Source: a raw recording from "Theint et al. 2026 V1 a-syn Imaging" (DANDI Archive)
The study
Lewy body dementias involve alpha-synuclein aggregates in cortical neurons and impaired visual perception. The authors inject primary visual cortex (V1) of Thy1-jRGECO1a mice with alpha-synuclein pre-formed fibrils, which seed aggregates, or a control solution, then image the awake mice through a cranial window over months.

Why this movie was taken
It is one of many recordings collected to measure spontaneous and visually evoked activity. This awake, head-fixed mouse was filmed 5 months after injection; the file does not say which injection. Two-photon imaging of upper-layer V1; jRGECO1a brightens when neurons and their processes fire and does not report aggregates. Left: fluorescence. Right: rise above baseline (dF/F, each pixel's 30th percentile in the clip), same field, black 0% to white +63%; faint flickering grain is photon noise. By protocol, gratings in one of 8 directions were shown to the opposite eye for 1 s, with 3 s of gray between; onsets and directions are not in the file. The clip is a 59.6 s excerpt, 150 frames, each averaging 4 raw frames taken at 10 Hz (0.4 s per frame). Pixels 1.1 µm. Frames were rigidly aligned and smoothed; motion in depth and bleaching are uncorrected. It may be uneventful.

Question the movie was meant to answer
Which cells or processes in this field change brightness, when, and how strongly, during the grating session?

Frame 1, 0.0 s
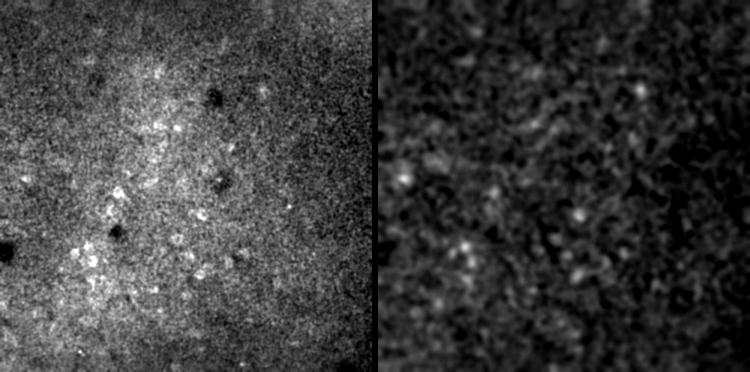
Excitatory pyramidal neurons in upper-layer V1 carry jRGECO1a here, as expected from the Thy1 promoter. Their cell bodies, roughly 10 µm across, stand out as small bright spots and rings. The rings fit an indicator that fills cytoplasm and is kept out of the nucleus by its export signal [PMC6181368]. Around them, the grainy glow is neuropil, the unresolved mix of dendrites and axons, and the round dark gaps are probably blood vessels, which hold no indicator.

When a neuron fires, calcium enters through voltage-gated channels and the indicator brightens, then fades quickly, with a half-decay of 0.11–0.18 s in Thy1-jRGECO1a lines [PMC6181368]. A 0.4 s frame therefore sums spikes rather than resolving them. In mouse V1, neurons preferring different directions are intermingled, so a grating should recruit a scattered subset, while arousal or movement can shift many cells and the neuropil together. The session probes whether such recruitment survives months after injection, although this animal's injection is unknown.

At this moment activity is sparse and modest. A small cluster beside one vessel, a cell near the left edge and a few scattered cells sit above their own baseline, over a weak, diffuse rise of the neuropil of about 8%. These cells may be responding to a grating or firing spontaneously; one frame cannot tell.

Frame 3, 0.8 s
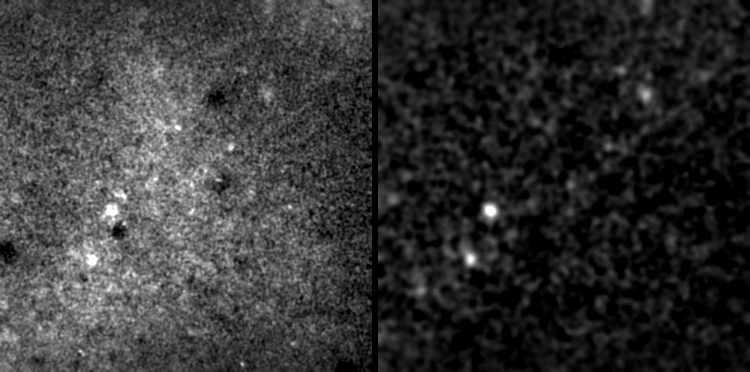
Firing has narrowed to two neurons while most of their neighbours go quiet. The cell body bordering the vessel was barely above baseline at first. It brightens modestly by 0.4 s, then reaches the top of the scale, about +63% or more, by 0.8 s. Such a stepwise climb suggests several spikes in quick succession, with calcium entering faster than the cell clears it. A second neuron, in the cluster already active at the start, also brightens strongly at 0.8 s as its immediate neighbours fade.

The cell near the left edge and most of the scattered cells have dropped toward baseline, a fall quick enough for jRGECO1a's decay, though a small shift in depth could also hide some of them. The diffuse neuropil elevation fades slightly too. Opposite changes in neighbouring cells argue against a shared arousal surge and fit selective recruitment, whether by a grating or spontaneously.

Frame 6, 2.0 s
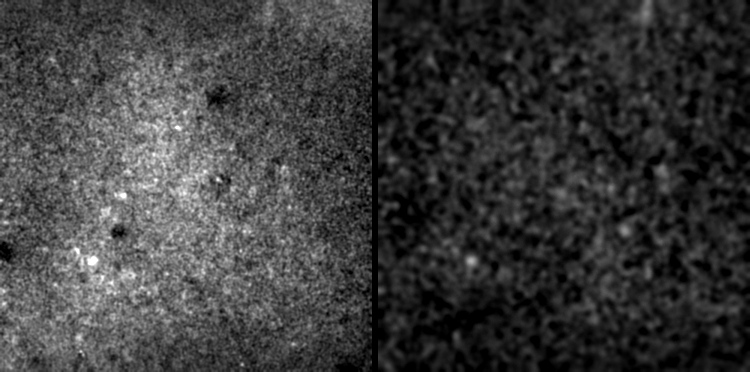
Activity passes from one neuron to another instead of spreading across the network. The cell bordering the vessel drops from the top of the scale at 0.8 s to slightly above baseline at 1.2 s and is lost in the background by 1.6 s, as expected when spiking stops and calcium is cleared. As it fades, a neuron on the far side of the field, weakly raised at 1.2 s, reaches about +63% or more at 1.6 s, then is nearly back down by 2.0 s, probably a short burst. The neuron in the cluster that brightened alongside the first falls only partway and stays moderately elevated, so it probably keeps firing at a lower rate.

The central neuropil lifts slightly at 2.0 s, perhaps weak shared input or a small depth shift. Peaks 0.8 s apart could be spontaneous firing or different phases of one grating response; without onsets, neither is favoured.

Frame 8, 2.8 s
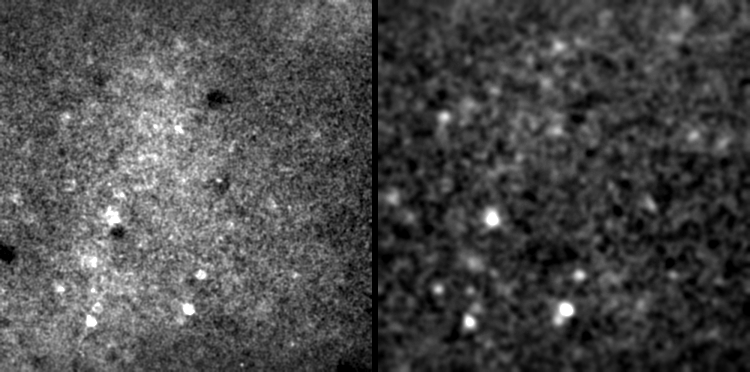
Ten or more neurons now become active together over a field-wide rise of the neuropil, the first clearly coordinated event of the clip. By 2.4 s a cell bordering the vessel and a neuron deep in the lower field both reach about +63% or more, and they stay there at 2.8 s. The vessel-side cell is a neighbour of the one that fired at 0.8 s, centred about 10 µm closer to the lumen; the earlier cell rises only weakly beside it. A dimmer neighbour touches the lower-field neuron. One lower-left neuron keeps climbing through 2.8 s, and several upper cells and a cell near the left edge join at lower levels. Because jRGECO1a falls by half in under 0.2 s in these mice, the plateau suggests repeated spiking.

The neuropil jumps by about 6% in one frame, to the highest level so far, while the neuron that had stayed moderately active since 0.8 s sinks toward background. Local processes are thus driven broadly while only chosen cell bodies fire hard. A grating would fit well, since in mouse V1 gratings drive neuropil more reliably than neighbouring cell bodies [PMC5519560]. A spontaneous or movement-linked ensemble remains possible. The cell outlines and vessels keep their pattern, so a large shift in depth is unlikely to have created the synchrony.

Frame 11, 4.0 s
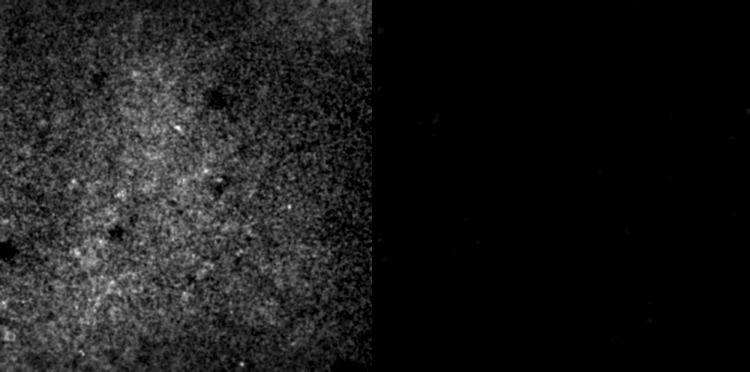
The coordinated event ends as its neurons stop firing and the surrounding neuropil falls with them, past its usual level. At 3.2 s the cell bordering the vessel, the neuron deep in the lower field and the lower-left neuron are still above baseline, though far dimmer; by 3.6 s they are almost gone apart from faint remnants. The neuropil loses about 14% within the first 0.4 s, slightly more toward the right, which jRGECO1a's half-decay of under 0.2 s in these mice allows once input stops. It keeps sinking, to about 13% below its own baseline by 4.0 s.

That baseline is a low percentile of an awake cortex's ongoing activity, not silence, so a pause in local input can carry the neuropil beneath it. Cell and vessel patterns hold, and small steady puncta, probably indicator stranded in lysosomes that no longer reports calcium [PMC4846379], keep their contrast. A large shift in depth or a general loss of light should have changed them. A real lull after the shared response is therefore the likelier cause. Blood volume could add a little, since gratings slightly dim calcium-independent GFP in mouse V1 [PMC12119086]. The display clips everything below baseline to black, so it exaggerates the emptiness of the field.

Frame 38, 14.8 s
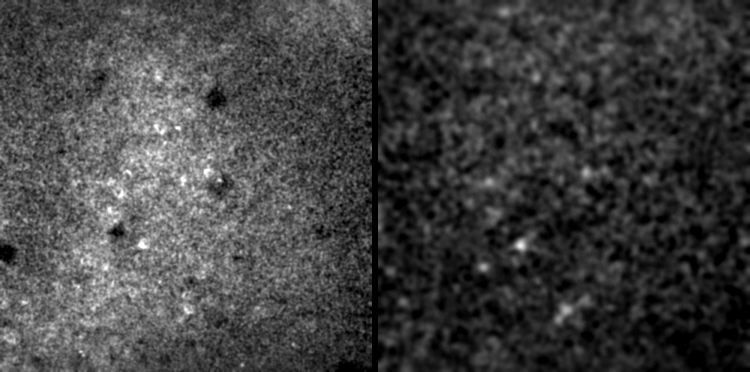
V1 settles into a regular beat: about every 4 s the neuropil lifts and a different small set of neurons fires with it. The field is back near baseline by 4.8 s. At 6.4–7.2 s a lower-field neuron, which had been moderately active at 2.8 s, holds about +63% or more while the neuropil rises by about 12% and several lower cells join at 6.8 s. By 8.4 s the field is quiet again.

At 10.4–10.8 s one left-side neuron reaches about +63% or more while a lower-left cell and two upper cells brighten. By 11.2 s those others have faded, but the left-side neuron stays high and an adjacent one joins it, so the pair probably spikes past the others. Cells and neuropil then sink together, below baseline by 13.6 s. At 14.4 s they rise again, with a neuron near a vessel and two lower ones well above the surround, one of them the lower-field neuron that led at 2.4–2.8 s; they ease by 14.8 s.

Lifts at about 2.6, 6.6, 10.4 and 14.6 s match the grating cycle, and changing directions would recruit different cells. Quick returns to baseline suit jRGECO1a's fast decay, so the shared rises are probably stimulus-driven neuropil calcium, although no onset record confirms it.

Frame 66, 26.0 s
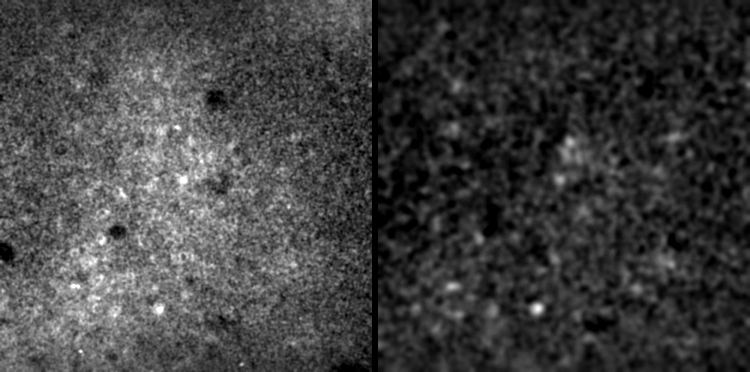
V1 again activates small, changing sets of neurons, but it also shows field-wide lifts with few or no strongly firing cell bodies. The neuropil dips about 10% below baseline at 16.0 s, recovers first on the right at 16.8 s, and rises at 17.2 and 18.4–18.8 s without any strong somatic burst. Two cells at the left edge and a central one flare at 20.0 s, between expected beats.

At 22.0 s a lower-left neuron reaches about +63% or more and stays raised at 22.4 s, when two other cells flare and a mid-left one fades. One of the two is the left-side neuron that led at 10.4–11.2 s. By 23.2 s they are largely gone. Neuropil and cells sink together, deepest at 24.0 s, and recover by 24.8 s, again without a strong somatic burst. Diffuse input to dendrites and axons can thus rise with little local output.

At 25.6 s a lower-left neuron peaks with weaker neighbours and two central cells. By 26.0 s it has partly faded, while a lower neuron, faint before, becomes the strongest. This handover fits separate spike bursts.

The 18.4 and 22.2 s lifts keep the 4 s spacing and fit grating-driven recruitment; those at 17.2, 20.0 and 24.8 s do not, so spontaneous or behavioural drive is mixed in. The cells and vessels keep their pattern through the dips, which makes movement in depth an unlikely main cause.

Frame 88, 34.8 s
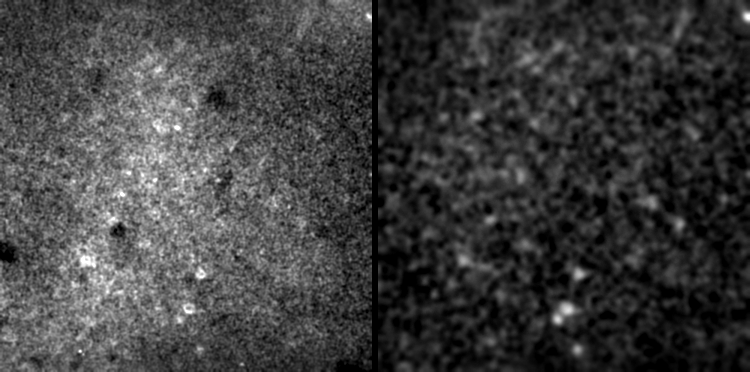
V1 produces three strong grating-paced responses, and the last resembles the first large event of the clip. At 26.4–26.8 s the neuropil rises by about 15% and an upper-left neuron, the lower-field neuron and several central and lower-left cells brighten strongly. All fall by 27.2 s, when the neuropil is back at baseline in one frame. At 30.4 s a group of upper neurons and one right-side cell fire over another lift. By 31.2 s the neuropil has returned to baseline, yet one upper cell near a vessel stays bright, so it probably spikes longer. A fall within 0.4 s is what jRGECO1a's half-decay of under 0.2 s in Thy1 mice permits [PMC6181368], so it needs no movement.

Between beats, a few lower-left cells brighten at 32.4 s, a neuron near the lower edge stays raised from 32.0 to 33.6 s, and a mid-upper neuron peaks at 32.8 s and fades through 33.6 s. These isolated time courses fit their own spike bursts.

At 34.4–34.8 s the neuropil rises again and a touching lower pair, their neighbour and a vessel-side cell become active. The same cells took part at 2.4–2.8 s. That gap is 32 s, eight grating cycles, as expected if the eight directions recur in a fixed order. A direction-selective response is therefore likely, though one repeat does not prove it.

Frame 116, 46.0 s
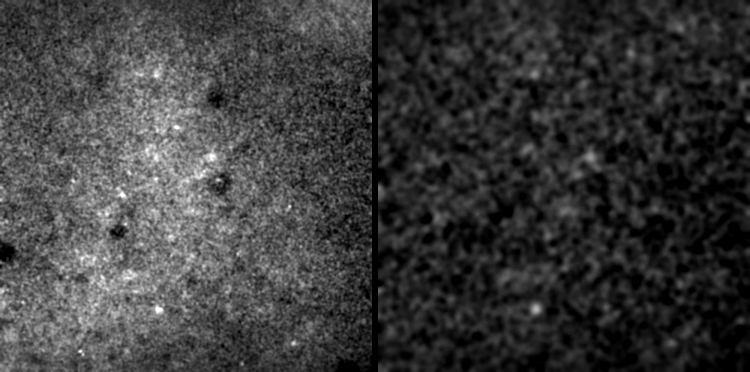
V1 neurons keep answering on the 4 s beat, and the cells that lead are those that led 32 s earlier. At 38.4–39.2 s the neuron that dominated at 6.4–7.2 s again holds about +63% or more, with other lower and left-side cells over a 15% neuropil lift. At 42.4 s an upper neuron near a vessel peaks, joined at 42.8 s by a left-side neuron; both had fired at 10.4–10.8 s. Two more sets returning after eight grating cycles strengthen the case that gratings in a fixed order of directions recruit them.

Other firing is off the beat. A mid-upper neuron flares at 43.6 s against falling neuropil and is gone at 44.0 s. A cell bordering the central vessel rises at 44.8 s and is joined by neighbours at 45.6 s. By 46.0 s they have weakened and a lower neuron is the strongest; the touching pair from 34.8 s is quiet.

The dimming crosses the field: the right side drops first at 42.4 s, the left by 44.0 s, and recovery at 44.8 s is stronger on the right. Crossing about 0.4 mm in over a second is slow for most cortical activity waves. Unequal input or blood volume across the field are possible, but unchanged cell and vessel patterns give no sign of a tilting plane. At 42.4 s a lower-left elongated process also brightens, possibly an active dendrite.

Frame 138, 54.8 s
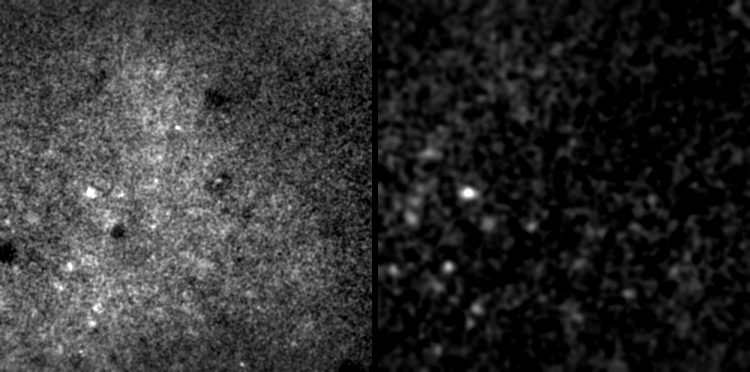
Grating-paced recruitment continues, and one left-side neuron gives one of the clearest cell-specific responses of the clip. At 46.4–46.8 s a neuron near the lower vessel, the lower-field neuron with its touching partner and a nearby cell brighten strongly together; most of this set was active at 14.4–14.8 s. At 50.4 s the neuropil makes its largest lift so far, about 19% above baseline, with only moderate somatic rises; a different left-side neuron peaks at 50.8 s. Almost the whole field then sinks, below baseline by 52.0 s, yet a cell at the lower edge was bright at 51.6 s and still raised at 52.0 s, and a central-lower neuron followed at 52.4 s. Firing continues during these dips.

The highlighted left-side neuron is inconspicuous at 53.6 s, starts to rise at 54.0 s as the neuropil lifts, reaches about +63% or more at 54.4 s, and stays near that level at 54.8 s while the neuropil falls back. A shared change in the image should not spare one cell body, so repeated spiking is the best explanation. A lower-left neuron also stays raised. Both fired at 22.4–22.8 s, again eight grating cycles earlier, which fits tuning to the same direction.

The right side dims first again at 54.8 s, as at 42.4 s. That recurring lead probably belongs to the field-wide rhythm, but its cause is not visible.

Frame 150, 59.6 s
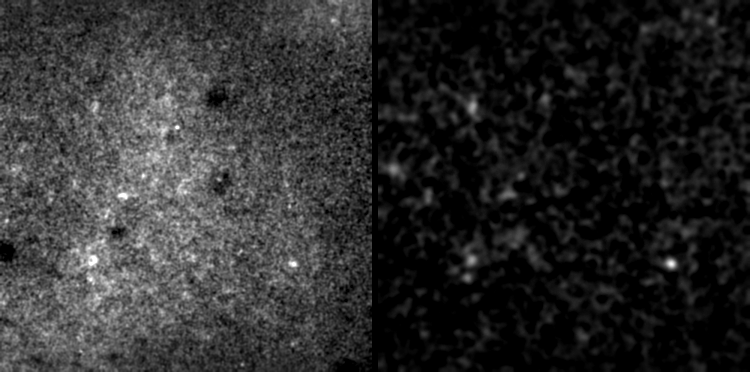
V1 ends the clip as it has run throughout, with small sets of neurons firing on the grating beat and others firing between beats. The strongly active left-side neuron of 54.8 s is faint by 55.2 s and at background by 55.6 s, when almost everything is below baseline; its spiking has probably stopped. At 56.4 s the neuropil lifts and four scattered left and central cells brighten, a lower neuron follows at 56.8 s, and by 57.2 s they have largely faded.

At 58.0 s a lower-left neuron fires. At 58.4 s it stays bright and an upper-left neuron reaches about the same level, near +60%, with a weaker cell near the lower edge; faint remnants of the two remain at 58.8 s. These three were also active at 26.4–26.8 s, 32 s before, although the neuropil lift is weaker this time. By 59.6 s one right-side neuron is bright over low neuropil, with weaker cells lower left. Such a rise confined to one cell is likely a spike burst.

Lifts at 54.0–54.4 and 58.0–58.4 s keep the 4 s spacing, so the one at 56.4 s is an extra event, perhaps spontaneous or linked to behaviour. Sets of cells returning after eight grating cycles make direction-selective responses likely. The unknown injection's influence cannot be read here.

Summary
In this V1 field, excitatory neurons fire in sparse sets that change from one grating cycle to the next and then return. Spikes admit calcium, jRGECO1a brightens, and clearance returns most cells to background within a frame or a few. Early on, a vessel-side neuron peaked at 0.8 s and another at 1.6 s. Coordinated sets then rose about every 4 s, at 2.4–2.8 s, 6.4–7.2 s, 10.4 s, 14.4 s and onward to 58.4 s, usually with the neuropil.

The neuropil follows the same rhythm: 4.0 s is its best-fitting period and explains about 44% of its variance. It peaks at 2.4–2.8 s of each 4 s cycle and is lowest about 1.4 s later, often below a baseline that is itself only a low percentile of ongoing activity. Cell and vessel patterns stay the same in bright and dim frames, and small steady puncta do not dim with the neuropil. Movement in depth or a general loss of light is therefore unlikely to be the main cause; a stimulus-driven rise and a lull after it fit better.

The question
Scattered cell bodies change most, several reaching about +63% or more, where the display saturates; neuropil changes broadly, from about 17% below to 14% above its median. The set of cells active on one beat is most like the set active 32 s later, eight cycles on: all seven such pairs match (correlations 0.19–0.34), while no other lag averages above about 0.01. Examples are the touching lower pair (2.4 and 34.4 s), a lower-field neighbour (6.4 and 38.4 s), an upper neuron (10.4 and 42.4 s) and a left-side neuron (22.4 and 54.4 s). Another recording of this mouse and one of a different mouse also repeat best at 32 s. With eight directions, this strongly suggests grating-locked, direction-selective responses shown in a fixed order. Which direction each cell prefers cannot be read, and each set is seen only twice. About two-fifths of the strongest brightenings fall within the 0.8 s peak of each cycle, twice chance; the rest, such as the right-side neuron at 59.6 s, are spread between beats and are probably spontaneous or linked to behaviour. The clip cannot show any effect of the injection, which is unknown.

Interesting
1. The lower-field neuron rises at about 2.6, 14.6 and 26.6 s, and again, 32 s later each time, at 34.6, 46.6 and weakly 58.4 s; one weaker rise at 38.4 s has no partner. It may answer several directions. Confidence in the repetition is high; the tuning curve needs many trials sorted by direction, with running and pupil records.

2. A neuron nearer the lower edge stays raised at 32.0–33.6 s while the field is dim, and rises again near 37–38 and 41.6 s, all off the beat. It could be firing spontaneously or with behavioural state. Gray-screen recordings with running and pupil records would test this.

3. The neuropil undershoots after most beats, and its right side leads by about 0.2 s. The undershoot could be suppression after the grating or the end of shared input, with a small contribution from blood volume. Monitor light leaking into the detector is unlikely to dominate, because the swings scale with local brightness and are small in vessel lumens. A calcium-independent second fluorophore would expose absorption and residual movement; gratings with the laser shuttered would expose leakage.

